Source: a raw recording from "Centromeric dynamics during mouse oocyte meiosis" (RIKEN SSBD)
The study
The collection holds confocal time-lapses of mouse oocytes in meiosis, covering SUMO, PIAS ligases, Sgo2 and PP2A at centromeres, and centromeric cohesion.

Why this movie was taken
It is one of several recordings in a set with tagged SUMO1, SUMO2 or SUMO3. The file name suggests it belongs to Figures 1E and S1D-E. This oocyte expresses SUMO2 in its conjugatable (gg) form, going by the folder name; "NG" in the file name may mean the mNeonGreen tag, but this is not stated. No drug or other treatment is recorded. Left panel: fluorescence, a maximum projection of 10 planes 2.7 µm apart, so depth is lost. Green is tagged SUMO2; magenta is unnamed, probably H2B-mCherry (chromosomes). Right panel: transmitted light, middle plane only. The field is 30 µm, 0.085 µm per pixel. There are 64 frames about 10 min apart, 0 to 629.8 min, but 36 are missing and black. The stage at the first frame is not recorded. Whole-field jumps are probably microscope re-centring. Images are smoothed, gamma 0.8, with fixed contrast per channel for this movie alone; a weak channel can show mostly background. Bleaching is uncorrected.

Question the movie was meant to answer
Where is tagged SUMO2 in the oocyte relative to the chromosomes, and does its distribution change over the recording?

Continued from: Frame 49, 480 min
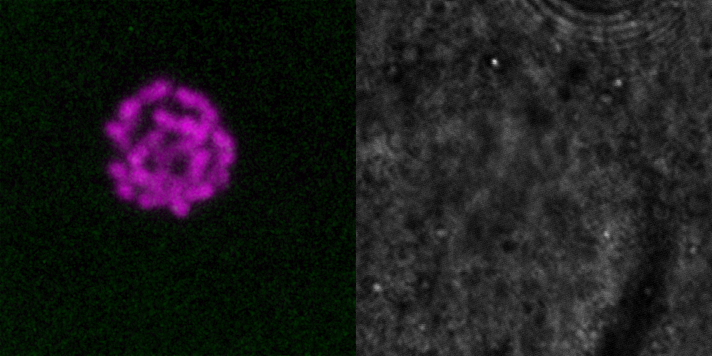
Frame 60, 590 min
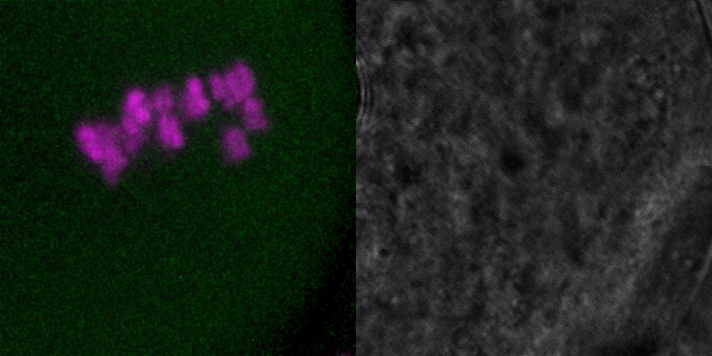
The oocyte has probably entered meiosis II and is gathering its chromosomes toward a second plate. The 11 µm set loosened by 520 min, then scattered quickly over at least 25 µm by 540 min, with a central file and several outliers. It now forms an uneven band about 17 µm long. Many separate bodies are two-lobed and 2-3.5 µm long, as expected of sister chromatids still joined at centromeres. Several lie across the band, fitting sister kinetochores pulled toward opposite poles, but one remains offset, so congression is incomplete. The band has turned by roughly 70°; spindle and whole-oocyte rotation cannot be separated.

SUMO2 changed most in this interval. At 490 min it still coated the compact set, and a very bright, chromatin-free SUMO2 body about 6 by 3 µm lay 7 µm away. It is probably the midbody left between oocyte and polar body, because sibling oocytes form a similar body between their two chromosome sets; it then left view. By 520 min chromosomal SUMO2 had sharpened into 10-15 foci, several at chromosome ends. Mouse centromeres lie at such ends, so these are probably centromeric, though unmarked. The foci were nearly gone by 540 min, as the chromosomes scattered, and none remain now. Deconjugation as CDK1 activity rises again would fit.

The diffuse haze is brighter and ends at the oocyte edge, supporting a cytoplasmic pool, though imaging depth may explain the brightening.

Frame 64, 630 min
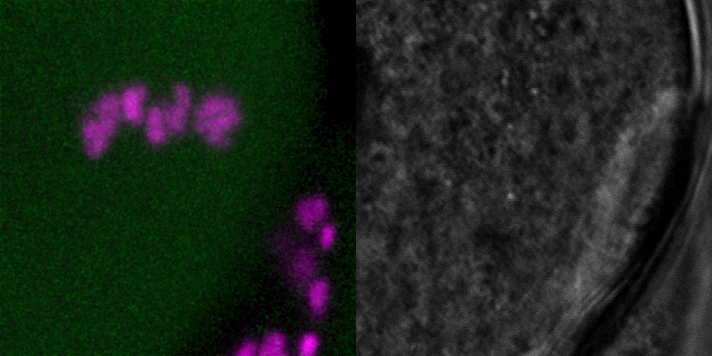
The oocyte has drawn its chromosomes into a narrower plate, probably meiosis II metaphase seen nearly edge-on. The offset chromosome had joined by 600 min. Its side loosened again by 620 min before pulling in, and the band has shortened from about 17 to 13 µm while slightly arched. Several sister pairs still lie across it, fitting opposing pulls on sister kinetochores. Unfertilized mouse oocytes normally arrest at this stage, but 30 minutes cannot show arrest.

A second chromosome set, barely at the field edge at 590 min, has entered view beyond the oocyte's SUMO2 edge as the oocyte shifted and its depth changed. These scattered, still condensed bodies probably belong to the first polar body, which strengthens the case for completed meiosis I. Their outer boundary is unclear, so a neighbouring cell remains possible.

SUMO2 forms a still brighter, even cytoplasmic haze, far weaker around the second set. Neither set is brighter in SUMO2 than its surroundings, so the foci of the transition between divisions have not returned at this second plate. Across the recording, then, nuclear SUMO2 disperses, chromosomal SUMO2 fades through prometaphase I, returns around anaphase I and is lost again in meiosis II.

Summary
A mouse oocyte resumes meiosis by dissolving its nucleus, then uses spindle microtubules (unlabelled here) to orient and divide paired homologues, while SUMO enzymes attach SUMO2 to proteins and SENPs remove it. At 0 min an intact nucleus holds SUMO2 throughout its nucleoplasm, with bright chromatin-associated patches. By 10 min the envelope has broken down and most SUMO2 has gone from view, probably diluted into the cytoplasm. By 70 min chromatin has condensed into scattered bivalents, which keep rearranging while their residual SUMO2 fades. Local rows at 160 min become a group-wide axis from 170 min, congression is clear by 270 min, and a probable metaphase I plate lies face-on at 340-420 min. Homologues probably separate between 420 and 470 min, in missing frames. SUMO2 is clearly back on the remaining chromosomes at 470-490 min, sharpens into foci by 520 min and is nearly gone at 540 min as they scatter. A probable meiosis II plate forms by 600-630 min without chromosomal SUMO2. A second set outside the oocyte's SUMO2 boundary at 630 min is probably polar body chromatin.

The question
SUMO2 changes place repeatedly. At 0 min it is nuclear, diffuse but enriched on chromatin and in bright bodies. At 10 min only a core in the chromatin mass and two foci remain. At 70 min one focus lies between bivalents, with a weak residue on the chromosomes; the focus has gone by 90 min and the residue fades to background by about 170 min. From 370 min a very weak signal reappears over the bivalents, near the detection limit. After probable homologue separation (470-520 min) SUMO2 is clearly enriched on the chromosomes, ending as 10-15 foci, several at chromosome ends. It is nearly lost by 540 min and absent at 590-630 min, while a cytoplasmic haze brightens. The foci are probably centromeric, but there is no centromere marker, and contrast fixed across a very bright nucleus could hide weak conjugates at other stages.

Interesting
1. Chromosomal SUMO2 peaks between the two divisions, when CDK1 activity is normally low, and is lost as meiosis II begins. Other SUMO2 oocytes of the set repeat this, so confidence in the event is high; the CDK1 link is a guess. SUMO2 might mark centromeres while cohesion there is being kept for meiosis II. A centromere marker, a non-conjugatable SUMO2 and PIAS or CDK1 inhibition timed to anaphase would test it.

2. One compact SUMO2 focus outlasts the nucleoplasmic pool, then vanishes between 70 and 90 min while bivalents persist. I am moderately confident that it is a dissolving SUMO-rich body rather than a chromosome component. Endogenous PML bodies have been reported absent from mouse oocyte nuclei (PMC9194678), so its make-up is open. Imaging it with candidate SUMO-body and centromere markers, with SENP inhibited, would test this.

3. At 490 min a bright SUMO2 body without chromatin lies beside the divided chromosomes, and sibling oocytes form one between their two sets. It is probably in or near the midbody, but could be an aggregate of tagged protein. Confidence is moderate. A midbody marker such as MKLP1, and a non-conjugatable or untagged fluorescent control, would test it.

